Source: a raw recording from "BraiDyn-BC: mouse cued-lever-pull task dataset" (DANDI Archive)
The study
25 mice were trained over 15 sessions to pull a lever after a tone for water, while activity across the dorsal cortex and behaviour were recorded. The same mice were also imaged at rest and, under anaesthesia, during sensory stimulation. The collection was made to relate cortex-wide activity to movement and to behavioural change during learning.

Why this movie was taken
It is one resting-state recording, after training day 15, of a satiated, awake, head-fixed male (VG1-GC#124, VGluT1-Cre::Ai162, 122 days old). There are no tones or rewards; the lever is free to pull. GCaMP6s in excitatory neurons reports population calcium, imaged through the intact skull. Left panel: blue-excited fluorescence, fixed contrast. Right panel: blue minus violet dF/F (reduces blood-flow signals; some remain on vessels) against each pixel's 25th percentile in this clip, -4.1% (black) to +23.1% (white). Olfactory bulbs top, visual cortex bottom, left hemisphere left. The 0-59.4 s excerpt averages 9 raw frames per frame (about 0.3 s), blurring faster events; single cells are not resolved. Scale not recorded. Lever pulls: 24.6 s, then repeatedly 30.5-45.2 s (longest 32.9-38.0 s); no licks detected. Load-sensor movement is about 1.4-2.9 times session average from 30 to 46 s, mostly lower otherwise. The clip was not chosen for its content.

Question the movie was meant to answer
Where and when does dorsal cortical activity change at rest, and does it relate to spontaneous lever pulls or body movement?

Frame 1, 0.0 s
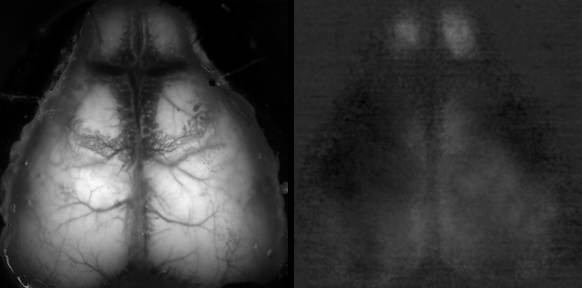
The dorsal cortex of this awake mouse is close to its quiet baseline, while the olfactory bulbs are already active. Excitatory neurons carry GCaMP6s, which brightens when spiking and synaptic input raise their calcium, so each pixel pools many cell bodies, dendrites and axons. Through the intact skull, the raw fluorescence shows both bulbs and both hemispheres, from frontal motor areas through somatosensory to retrosplenial cortex along the midline and visual cortex behind. Blood absorbs the light, so the midline sinus and the branching surface vessels look dark.

These areas are coupled by thalamic loops, long-range axons and the corpus callosum; in other awake mice, movement and arousal raise activity across much of this network. With no tones or rewards, this recording asks whether that coupling appears around self-initiated pulls and body movement.

No pull is recorded at this moment. In the dF/F signal both bulbs stand out, the right more than the left, probably from mitral and tufted cells driven by odour or sniffing. Cortex is only faintly raised, along the medial and posterior areas and more in the right hemisphere, while left lateral sensorimotor cortex sits lower. That asymmetry is weak, and residual blood signal could contribute.

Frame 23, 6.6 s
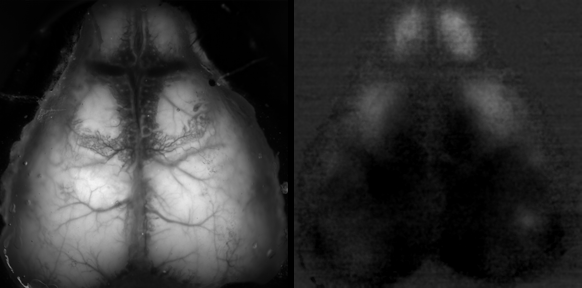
The resting cortex reorganises from second to second, with no lever pull to drive it. By 1.2 s a right parietal-somatosensory zone and a posterolateral patch, probably lateral visual or auditory cortex, are active; by 2.1 s activity is more bilateral along the lateral margins. Two bilateral frontal-to-lateral sensorimotor events follow, at 2.7-3.0 s and 3.9 s, each over within about a second. The second reaches 8-10% in anterolateral frontal cortex, the strongest cortical signal so far. Visual areas rise on both sides at 4.5 s and are stronger on the left by 5.7 s. At 6.6 s matched anterolateral frontal patches are active, while most medial and posterior cortex has fallen below its reference level.

Mirror-image activation suggests shared callosal or thalamocortical drive. The frontal patches may lie in orofacial or premotor cortex, so whisking or jaw movement is possible, but no licks were detected and the load sensor stays near or below average. The broad fall could reflect withdrawal of excitation; residual blood signal may contribute.

Both bulbs drop below reference during each frontal-lateral event, then are bright again by 6.0 s. Such swings fit bouts of sniffing better than steady odour drive; in other mice each sniff gives a small response across all glomeruli without odour [PMC3610170]. The right-sided cortical bias at the start was transient.

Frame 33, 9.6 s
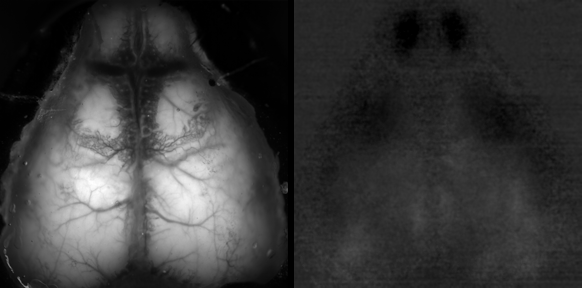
The cortex switches from a frontal-lateral to a medial-posterior pattern without any lever pull. The paired frontal patches persist until about 7.8 s, but by 8.1 s they have faded as medial and parietal cortex recovers from its low state. At 8.7-9.0 s two strips flanking the midline, probably retrosplenial cortex, are modestly active while the frontal zones fall below reference. In other mice, strong opposition between anterior and posterior cortex was seen under anaesthesia rather than in the awake state [PMC5648115], so this is better read as a passing pattern than a standing antagonism; shifting thalamocortical or long-range cortical drive could do it. By 9.6 s the weak activity has spread into posterior, probably visual, areas.

A right posterolateral focus, probably lateral visual or auditory cortex, grows from 6.9 to 7.8 s and is gone by 8.7 s. With no matching left focus, it suggests local or one-sided input rather than brain-wide arousal.

Both bulbs dip, rebound at 8.1 s, then drop below reference together, perhaps as sniffing changes. Part of so quick a fall could be residual blood signal.

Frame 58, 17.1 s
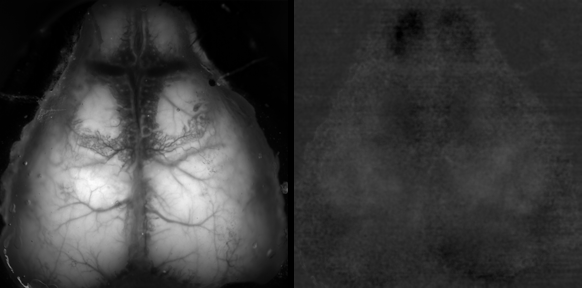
The cortex passes through a deep lull and then two brief, bilateral sensorimotor events, well before the first lever pull. By 10.8 s activity has fallen across most areas, and at 12.0 s matched oblique bands of parietal-somatosensory cortex are lowest. This is reduced activity rather than silence, since the reference is each pixel's own 25th percentile.

At 13.2 s both bulbs are strongly active, the right more so, and the right posterolateral focus returns alone, supporting a recurring local or one-sided input. By 14.7 s both bulbs have dropped, while frontal-to-lateral somatosensory cortex is active on both sides and posterior cortex stays low. That order could mean a sniff followed by whisking or orofacial movement, though spontaneous thalamocortical or callosal drive would also fit.

That event is over by 15.9 s, leaving paired medial frontal, probably motor, areas low. A second event rises at 16.2-16.5 s, with frontal-to-somatosensory arcs and the retrosplenial strips active together at about 2-5%. The corrected signal then steps up across the whole field, sinus included, at 16.8 s while the raw fluorescence is already falling, so that last step is probably a correction artefact. By 17.1 s cortex is nearly even, with weak parietal activity, and the bulbs have dropped again after brief recoveries, more on the left.

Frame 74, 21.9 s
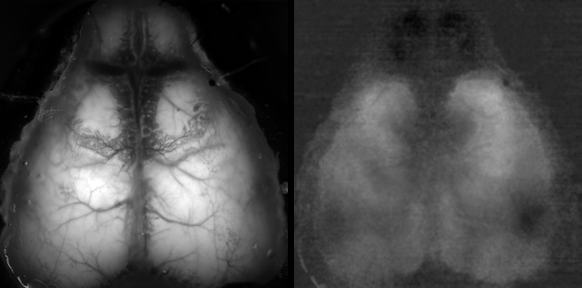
The cortex moves from brief regional events into the broadest activation so far, 2.7 s before the first recorded pull. Two strips flanking the midline, probably retrosplenial cortex, are active at 18.0 s; by 18.6 s activity is strongest in left posterior, probably visual, cortex, with a weaker right counterpart. Medial cortex rises along its length at 19.5 s, then quietens by about 20.1 s.

At 20.7-21.0 s matched frontal-to-lateral sensorimotor bands activate, and by 21.3 s medial cortex is low. By 21.9 s activity also includes parietal, retrosplenial and visual areas, as if a sensorimotor event had merged into a network-wide rise. Arousal could drive this through thalamic and neuromodulatory inputs; whole-body movement is a weaker candidate, because the load sensor reads only about 0.4 of its session average. The gap before the pull is too long to call it preparation from one example.

The right posterolateral site dips below reference at 18.6, 19.8 and 21.6 s and has only partly refilled by 21.9 s, with a weaker left partner at 21.6 s. That suggests local suppression that is mainly but not wholly one-sided, or residual blood signal. The bulbs are mostly low until about 20.1 s, recover briefly, mainly on the right, then fall as cortex rises, so they do not simply follow cortical state.

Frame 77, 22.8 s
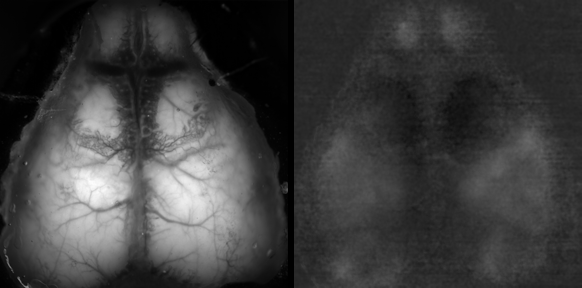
The broad activation collapses within about a second, in frontal and midline areas before the somatosensory ones, still 1.8 s before the first pull. Frontal cortex peaks at 21.9 s, and lateral and parietal somatosensory and visual cortex at 22.2 s. By 22.5 s a wedge of lateral and parietal somatosensory cortex stands out on both sides, strongest on the right. Frontal and retrosplenial areas halve by about 22.4 s, visual cortex by 22.5 s and somatosensory cortex by 22.7 s, so this is not a simple front-to-back sweep. By 22.8 s paired medial frontal, probably motor, areas are below reference while the wedges and small posterior patches persist weakly.

Sequential recruitment through frontal-to-somatosensory connections or thalamic loops would fit; steps this short are barely resolved by the averaging. GCaMP6s itself takes about 0.4-0.65 s to halve in other transgenic mice [PMC4177405], so the frontal fall implies that firing stopped almost at once, probably through lost excitation; local inhibition or imperfectly corrected blood signal could explain the undershoot.

The right posterolateral dip is gone by 22.2 s, so any separate control there was brief. Both bulbs jump above reference by 22.2 s and stay up as cortex falls, perhaps with renewed sniffing.

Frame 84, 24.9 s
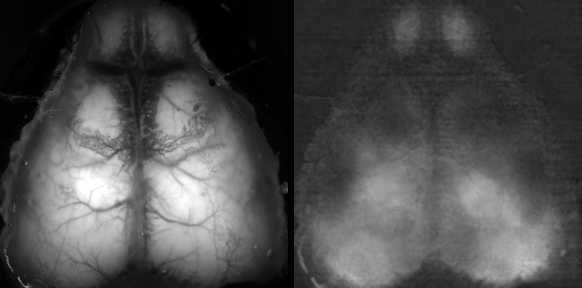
The first recorded pull, at 24.6 s, coincides with a bilateral parietal and visual activation rather than a frontal motor one. The frontal low moves to the anterolateral margins by 23.4 s. By 23.7 s, nearly a second before the pull, matched parietal foci, probably posterior parietal or trunk-hindlimb somatosensory cortex, reach about 8% with visual and retrosplenial activity beside them. The signal dips at 24.3 s, but the right focus persists; by 24.6 s it extends posterolaterally, and by 24.9 s parietal and visual areas on both sides are at about 12-14% while frontal cortex returns only slightly above reference.

The parietal rise could reflect postural adjustment or preparation; in other mice, somatosensory limb cortex was generally the most informative area about an upcoming self-initiated pull, with motor cortex next [PMC9671502]. The later visual rise could be arousal or movement input. One pull cannot separate these, and GCaMP6s lags firing. A brief forelimb-motor signal could also be blurred by averaging.

The bulbs alternate between high and low, perhaps with sniffing. They share the 24.3 s dip with cortex, so a common blood or illumination effect may contribute there.

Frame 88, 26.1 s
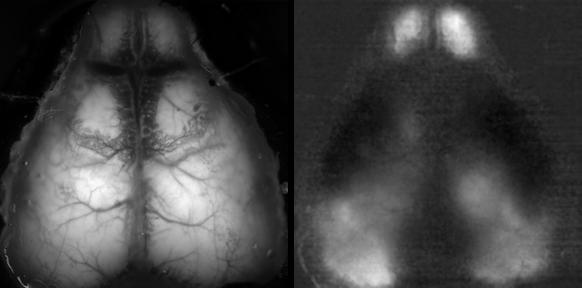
After the first pull, the posterior cortex peaks and then contracts into separate islands as sensorimotor and retrosplenial activity withdraws. The parietal areas are strongest at about 25.2 s and visual cortex at 25.2-25.5 s on both sides, 0.6-0.9 s after the pull. That lag fits movement feedback or arousal reaching visual cortex, partly stretched by slow GCaMP6s, but a spontaneous wave remains possible.

From 25.5 s the frontal-to-lateral sensorimotor bands fall symmetrically, ending well below reference at 26.1 s, with the midline retrosplenial strips following. Loss of shared thalamocortical drive or recruited inhibition could do this; delayed, undercorrected blood flow may deepen it. The hemispheres also diverge: a compact right parietal focus persists while its left partner fades, whereas visual activity ends stronger on the left. A faint left medial frontal patch is too brief to interpret.

Both bulbs brighten steadily, especially the right, probably with sniffing. Their rise against falling cortex argues against one common artefact across the whole field here.

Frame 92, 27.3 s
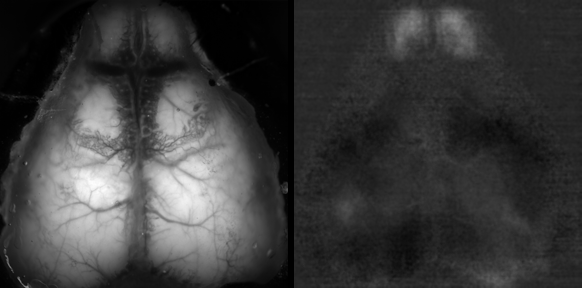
The posterior activation that followed the first pull dies away over about a second, returning the cortex to a weak, low-contrast state by 27.3 s, with no new pull. Left visual cortex, the stronger side at 26.1 s, fades almost completely by 27.0 s, while weaker right visual activity outlasts it near the posterior edge. The right parietal focus is also nearly gone by then. A fade this gradual fits firing that has largely stopped while GCaMP6s calcium signal decays, so activity probably ended earlier than the signal did.

A compact left posterolateral focus, perhaps lateral visual or auditory cortex, holds through 26.7 s and is still faint at 27.3 s. Its slower fall suggests prolonged local input, and shows that one-sided foci are not limited to the right hemisphere.

The frontal-to-lateral sensorimotor low becomes shallower, more on the left, consistent with recovering excitation or a fading blood-flow residual. Both bulbs weaken after 26.4 s and lose most of their right bias, perhaps as sniffing subsides.

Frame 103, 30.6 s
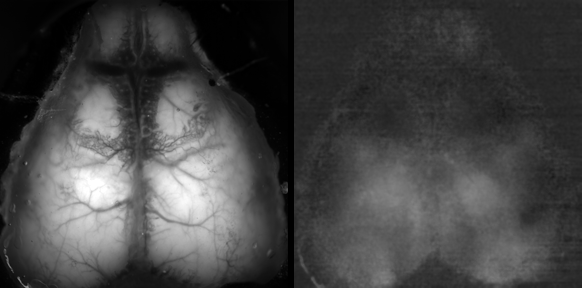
The posterior cortex leaves a lateral lull and activates as the second pulling bout begins, repeating the parietal-visual pattern of the first pull. Parietal, retrosplenial and medial frontal cortex first rise briefly and modestly at 28.2-28.5 s, to about 2-5%; visual areas join at 28.5 s, are almost alone by 28.8 s and have faded by 29.4 s. With no pull then and the load sensor at only 0.3 of average, neither pulling nor large body movement explains this; arousal or spontaneous thalamocortical drive could.

By 29.4 s the frontal-to-lateral sensorimotor areas are low while retrosplenial strips stay faintly active, and by 30.0 s the low covers lateral cortex on both sides, deepest at the right posterolateral site. By 30.3 s, in the averaged frame that just precedes or overlaps the 30.5 s onset, the retrosplenial strips and parietal areas are already at about 4-6%. At 30.6 s matched parietal areas reach 9% and visual cortex 6-7%, while frontal motor cortex stays near reference. So early a rise suggests that posture or preparation contributes as well as the pull; body movement also rises from about 30 s.

The bulbs drop at 27.9 and 30.0 s and recover partly after each, perhaps with sniffing. Lateral cortex is also low at both times, so residual blood signal could contribute.

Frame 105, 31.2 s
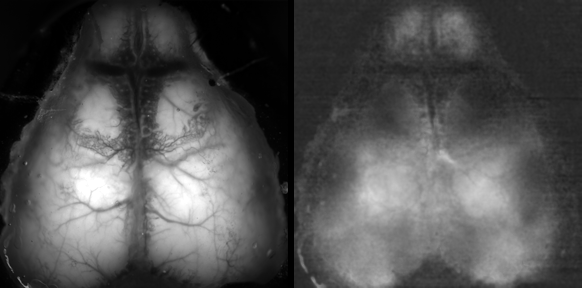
As the second pulling bout gets under way, the posterior cortex builds into strong, sustained activity instead of fading, while frontal motor cortex takes little part. The paired parietal foci, probably hindlimb-trunk somatosensory or posterior parietal cortex, climb together by 3-4% every 0.3 s and reach about 16% on both sides at 31.2 s. Visual cortex rises to 11-12% and retrosplenial cortex fills in between, yet medial frontal cortex reaches only about 4-5%, and anterolateral frontal cortex and a lateral strip beside each parietal focus stay within a few percent of reference.

The load sensor has risen to about 1.4 times average, so this pattern fits limb and postural feedback through somatosensory thalamus plus arousal; the bilateral symmetry argues against a signal from the pulling forelimb alone. GCaMP6s build-up may exaggerate the climb.

Both bulbs rise together with cortex, perhaps because sniffing accompanies movement. The sharp streak along a vessel right of the midline is residual blood signal, so some of the broad rise may be too. The uncorrected parietal fluorescence itself climbs by 12-14%, however, so the subtraction enlarges this response rather than creating it.

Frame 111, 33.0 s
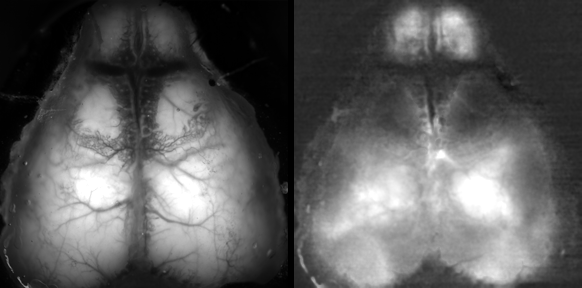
The parietal-somatosensory cortex stays active through the pulling bout and recruits its lateral neighbours, and its right side surges as the longest pull begins at 32.9 s. On the left, activity spreads from the focus by 32.4 s into an oblique band along the front edge of visual cortex, probably posterior barrel or higher visual cortex, which is still growing at 33.0 s. On the right, an anterolateral limb strengthens, probably in barrel or forelimb cortex. The lateral strips beside the foci double to about 6%, so they were recruited late rather than excluded.

The left focus levels off near 21% from 32.4 s. The right focus climbs by 32.7 s, before the pull, then reaches the top of the display range, about 23%, at 33.0 s, which hides its true height. Sensory feedback from ongoing movement would fit, with postural preparation possible; accumulated GCaMP6s calcium may add to it. Visual cortex only holds a plateau near 16%, as sustained arousal might, and medial frontal cortex stays at about 4-6%.

The bulbs dim near 32.4 s and then brighten sharply with the surge, perhaps a sniff. Midline vessel signal waxes and wanes, so blood contributes there.

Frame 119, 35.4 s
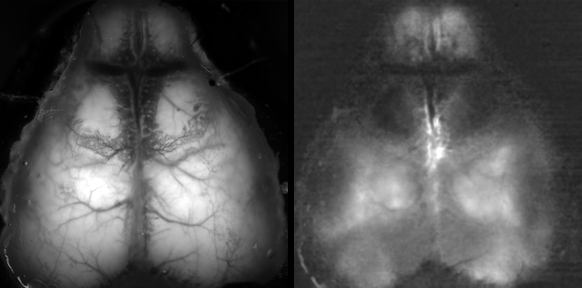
The parietal-somatosensory surge proves modest and transient: it peaks at about 33.0-33.3 s and declines to 16-17% on both sides by 35.4 s, although the pull lasts until 38.0 s. About three quarters of the response persists, so only the added, mainly right-sided part seems tied to the start of the pull, where posture or limb feedback may change most or sensory neurons may adapt. GCaMP6s decay may stretch the fall.

The right focus loses its lead over the left. Its anterolateral limb, which peaks slightly later at about 33.6 s, becomes a distinct patch, probably forelimb or barrel cortex, although a vessel crossing between them sharpens the division. Visual cortex outlasts the parietal peak on the right, reaching 19% at 33.9 s, then weakens by 35.4 s to 13% on the right and 9% on the left, so the arousal-like plateau is also fading. A frontal, probably motor, patch on each side sinks back to reference, deeper on the left, while cortex nearer the midline stays at about 4%. That is little net excitation rather than clear suppression.

The bulbs dim after 33.3 s, perhaps with less sniffing. Midline vessel signal stays high as cortex fades, so blood-flow change may distort the size of the decline.

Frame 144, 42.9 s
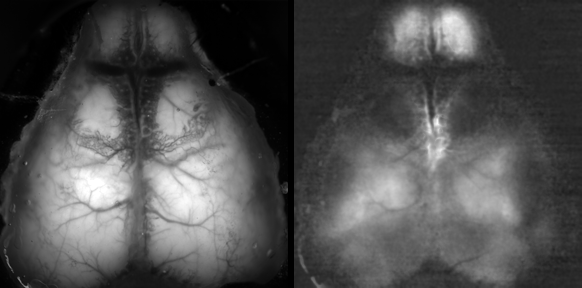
The parietal-somatosensory cortex stays active through repeated pulling, while the stronger hemisphere changes. At 36.6 s the left oblique band leads. From 36.9 to 37.8 s, late in the longest pull, the right anterolateral patch and then the right parietal focus strengthen to about 19%, and both weaken after release. From about 38.7 s the left parietal focus leads, and at 42.9 s it is still at 16% against 14% on the right. Changing limb loading or posture could shift sensory drive between hemispheres, although independent cortical fluctuation would also fit. A rise this late in the pull shows that the response is not tied to pull onset alone.

Visual cortex is already well below its peak by 36.0 s and drifts down to 6-7% by 40 s while somatosensory activity persists, so a shared arousal signal alone cannot explain both. Medial frontal cortex rises briefly to 8-9% on both sides at 36.6-37.2 s, its strongest response of the bout so far, and otherwise stays at about 3-6%; anterolateral frontal cortex stays near reference.

The bulbs peak near 36.9, 39.6 and 42.0 s and are weaker between, including during the right-sided surge, perhaps with bouts of sniffing. Midline vessel signal peaks with that surge, so blood may inflate it.

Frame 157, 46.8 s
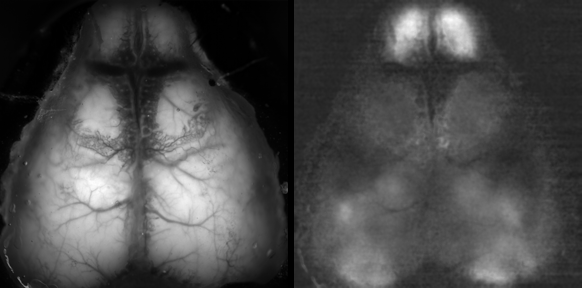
The parietal-somatosensory cortex disengages as the pulling bout ends, and the cortex shifts toward visual and frontal activity. Both somatosensory bands hold at about 15% to 45.0-45.3 s, as pulling stops at 45.2 s, then halve to about 7.5% by 46.8 s, with a small left lateral focus, probably barrel or higher visual cortex, outlasting the rest. Losing limb and postural feedback as movement subsides would explain this, with GCaMP6s decay stretching the fall.

Visual cortex instead strengthens on both sides from 45.0 s, to 9-10%, concentrating near its posterior edge. It cannot simply be following pulling; lingering arousal or a spontaneous wave may drive it. Frontal, probably motor, areas sit at 1-4% until 45.6 s, then rise to about 4-6% by 46.5 s, slightly more on the right. The rise starts from a low but not suppressed level, so orofacial movement or a shift of state is as likely as release from inhibition.

Midline vessel signal peaks near 43.5 s and halves by 45.0 s while somatosensory activity is still high, so that vascular component does not account for the cortical response. Both bulbs stay strongly active, peaking near 45.0 s, so sniffing probably continues after the bout.

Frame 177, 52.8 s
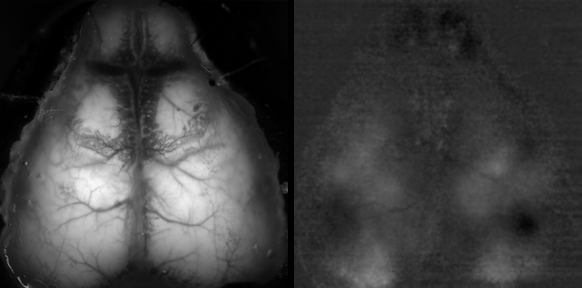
With pulling over, the cortex organises a second, slower bilateral event: lateral somatosensory areas, probably barrel and orofacial cortex, rise from about 48.3 s while the medial parietal focus fades, and visual cortex builds to a peak near 50.7 s, strongest on the left at 17%. Both wane by 52.8 s, leaving weak sensorimotor patches. A visual peak 5.5 s after the last pull is too late to be lingering GCaMP6s calcium from the bout, and the load sensor is at its lowest, 0.1 of average, so body movement does not explain it either. Arousal or spontaneous thalamocortical drive is more likely. Whisking, which the load sensor may miss, could recruit the lateral areas, and the low midline retrosplenial strip at 49.5-49.8 s recalls the earlier lateral-medial contrast.

The slight frontal rise is gone by 48.9 s, so it was brief. The right posterolateral site is below reference at 48.0-48.9 s, fills partly during the visual peak, and is deepest at 52.8 s, again with a weaker left partner; inhibition or residual blood signal could produce it.

The bulbs fade by 48.9 s, return briefly at 51.9 s, then drop below reference, mainly on the right, perhaps following sniffing bouts.

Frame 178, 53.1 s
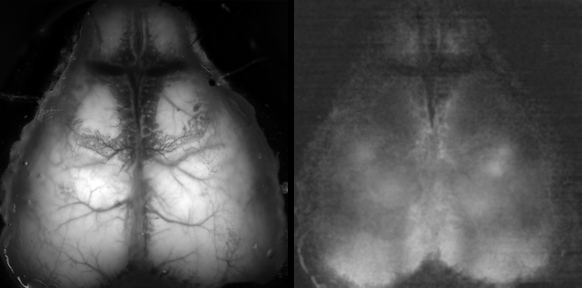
The cortex switches within about 0.3 s from a waning sensorimotor pattern to a broad bilateral activation, nearly 8 s after the last pull. Retrosplenial cortex rises most clearly, from near reference to two bright strips at about 13% along the posterior midline, while visual cortex strengthens and widens on both sides. The right lateral somatosensory patch persists and parietal areas roughly double, so medial cortex joins the lateral network here rather than replacing it, unlike the earlier alternation. Frontal motor areas rise much less, mainly beside the midline.

So synchronous a rise suggests a shared drive, probably an arousal shift or thalamocortical input. The load sensor is low, about 0.4 of average, so large body movement is not an obvious cause. The right posterolateral low and its left partner fill in at once, so whatever suppressed them was brief.

Both bulbs return from below reference, perhaps with a sniff. The sinuses stay near reference and only look dark because the tissue around them brightens. The left skull margin brightens too, so scattered light or blood signal may inflate part of the rise, but the uncorrected fluorescence jumps in the same regions, which supports neuronal activity.

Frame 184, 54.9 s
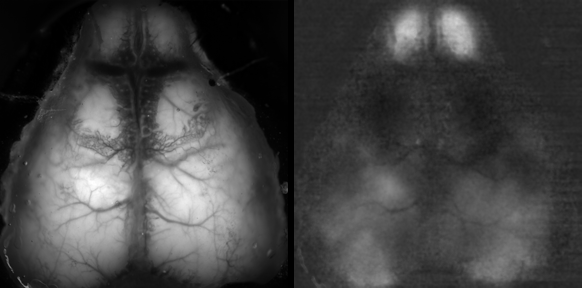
The broad activation peaks at about 53.4 s, then breaks down from front to back. Frontal, probably motor, areas, which had risen only to about 2-5%, lose half of that within about 0.3 s; their anterolateral part is slightly below reference by 53.7 s and lowest near 54.0 s on both sides. Retrosplenial strips halve by about 54.5 s, visual and parietal cortex by about 54.8-54.9 s, and the right lateral somatosensory patch is gone by 54.6-54.9 s. The frontal fall is about as fast as GCaMP6s allows, so firing there probably stopped abruptly; lost excitation is enough to explain it, while inhibition or residual blood signal could deepen the small undershoot. A compact left parietal focus persists, probably through local input or recurrent excitation. With no pull here, this parietal-visual remnant again is not specific to pulling, although the load sensor rises slightly above average from 54 s.

The contrast along the sinuses disappears by 53.7 s while visual and somatosensory activity remains, so a vascular signal did not create that pattern, though it may have inflated the onset.

Both bulbs rise, dim at 54.0 s, then become strongly active as cortex falls, perhaps with renewed sniffing; individual sniffs would be blurred.

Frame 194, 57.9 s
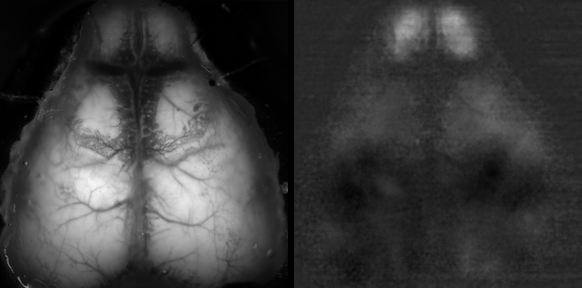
The cortex completes its front-to-back reversal: posterior activity dies away and weak frontal-to-lateral sensorimotor activity replaces it, with no lever pull. By 55.5 s left visual cortex has faded while the right lingers, and right lateral somatosensory cortex drops well below reference, more than the left. The cortex is nearly even at 57.0 s. Paired frontal-to-lateral bands, probably motor and orofacial cortex, then activate by 57.3 s, stronger on the right, while somatosensory areas behind them sink, on both sides by 57.9 s. Whisking or orofacial movement could recruit the bands; local inhibition or lost thalamic drive could lower their neighbours, with residual blood signal deepening the low.

The right posterolateral focus peaks near 55.8-56.1 s, and a left partner leads by 56.4 s. These sites, probably lateral visual or auditory cortex, may therefore share delayed drive, which weakens my one-sided interpretation. The left parietal focus outlasts its neighbours but is only faint by 57.9 s.

Both bulbs stay near their peak, about 17%, until 56.1 s, drop to roughly half by 56.7 s and then hold near 10%, perhaps with less sniffing.

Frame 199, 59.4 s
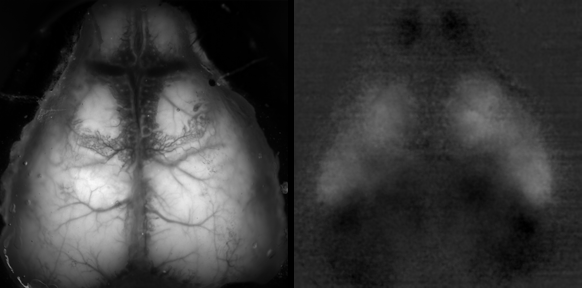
The frontal-to-lateral sensorimotor network activates twice on both sides, with no lever pull, while the olfactory bulbs shut down. The first pulse strengthens in frontal cortex by 58.5 s, then shifts into lateral somatosensory, probably barrel and orofacial, cortex by 58.8 s as the frontal part fades. By 59.1 s a compact right frontal focus leads, and at 59.4 s matched arcs run from frontal to lateral cortex. Whisking or orofacial movement could drive these pulses, as could spontaneous waves through frontal-somatosensory connections.

The somatosensory low is deepest at 58.2 s, then shrinks to paired posterolateral sites as activity advances toward it. That suggests recruitment of suppressed cortex, though residual blood signal may contribute. Medial and visual areas stay low, renewing the lateral-medial alternation, and reversing the parietal-visual pattern seen during pulling.

Both bulbs lose most activity by 58.2 s and are below reference by 59.1 s. So abrupt a drop exceeds simple GCaMP6s decay, so motion or blood signal may add to reduced sniff-driven input.

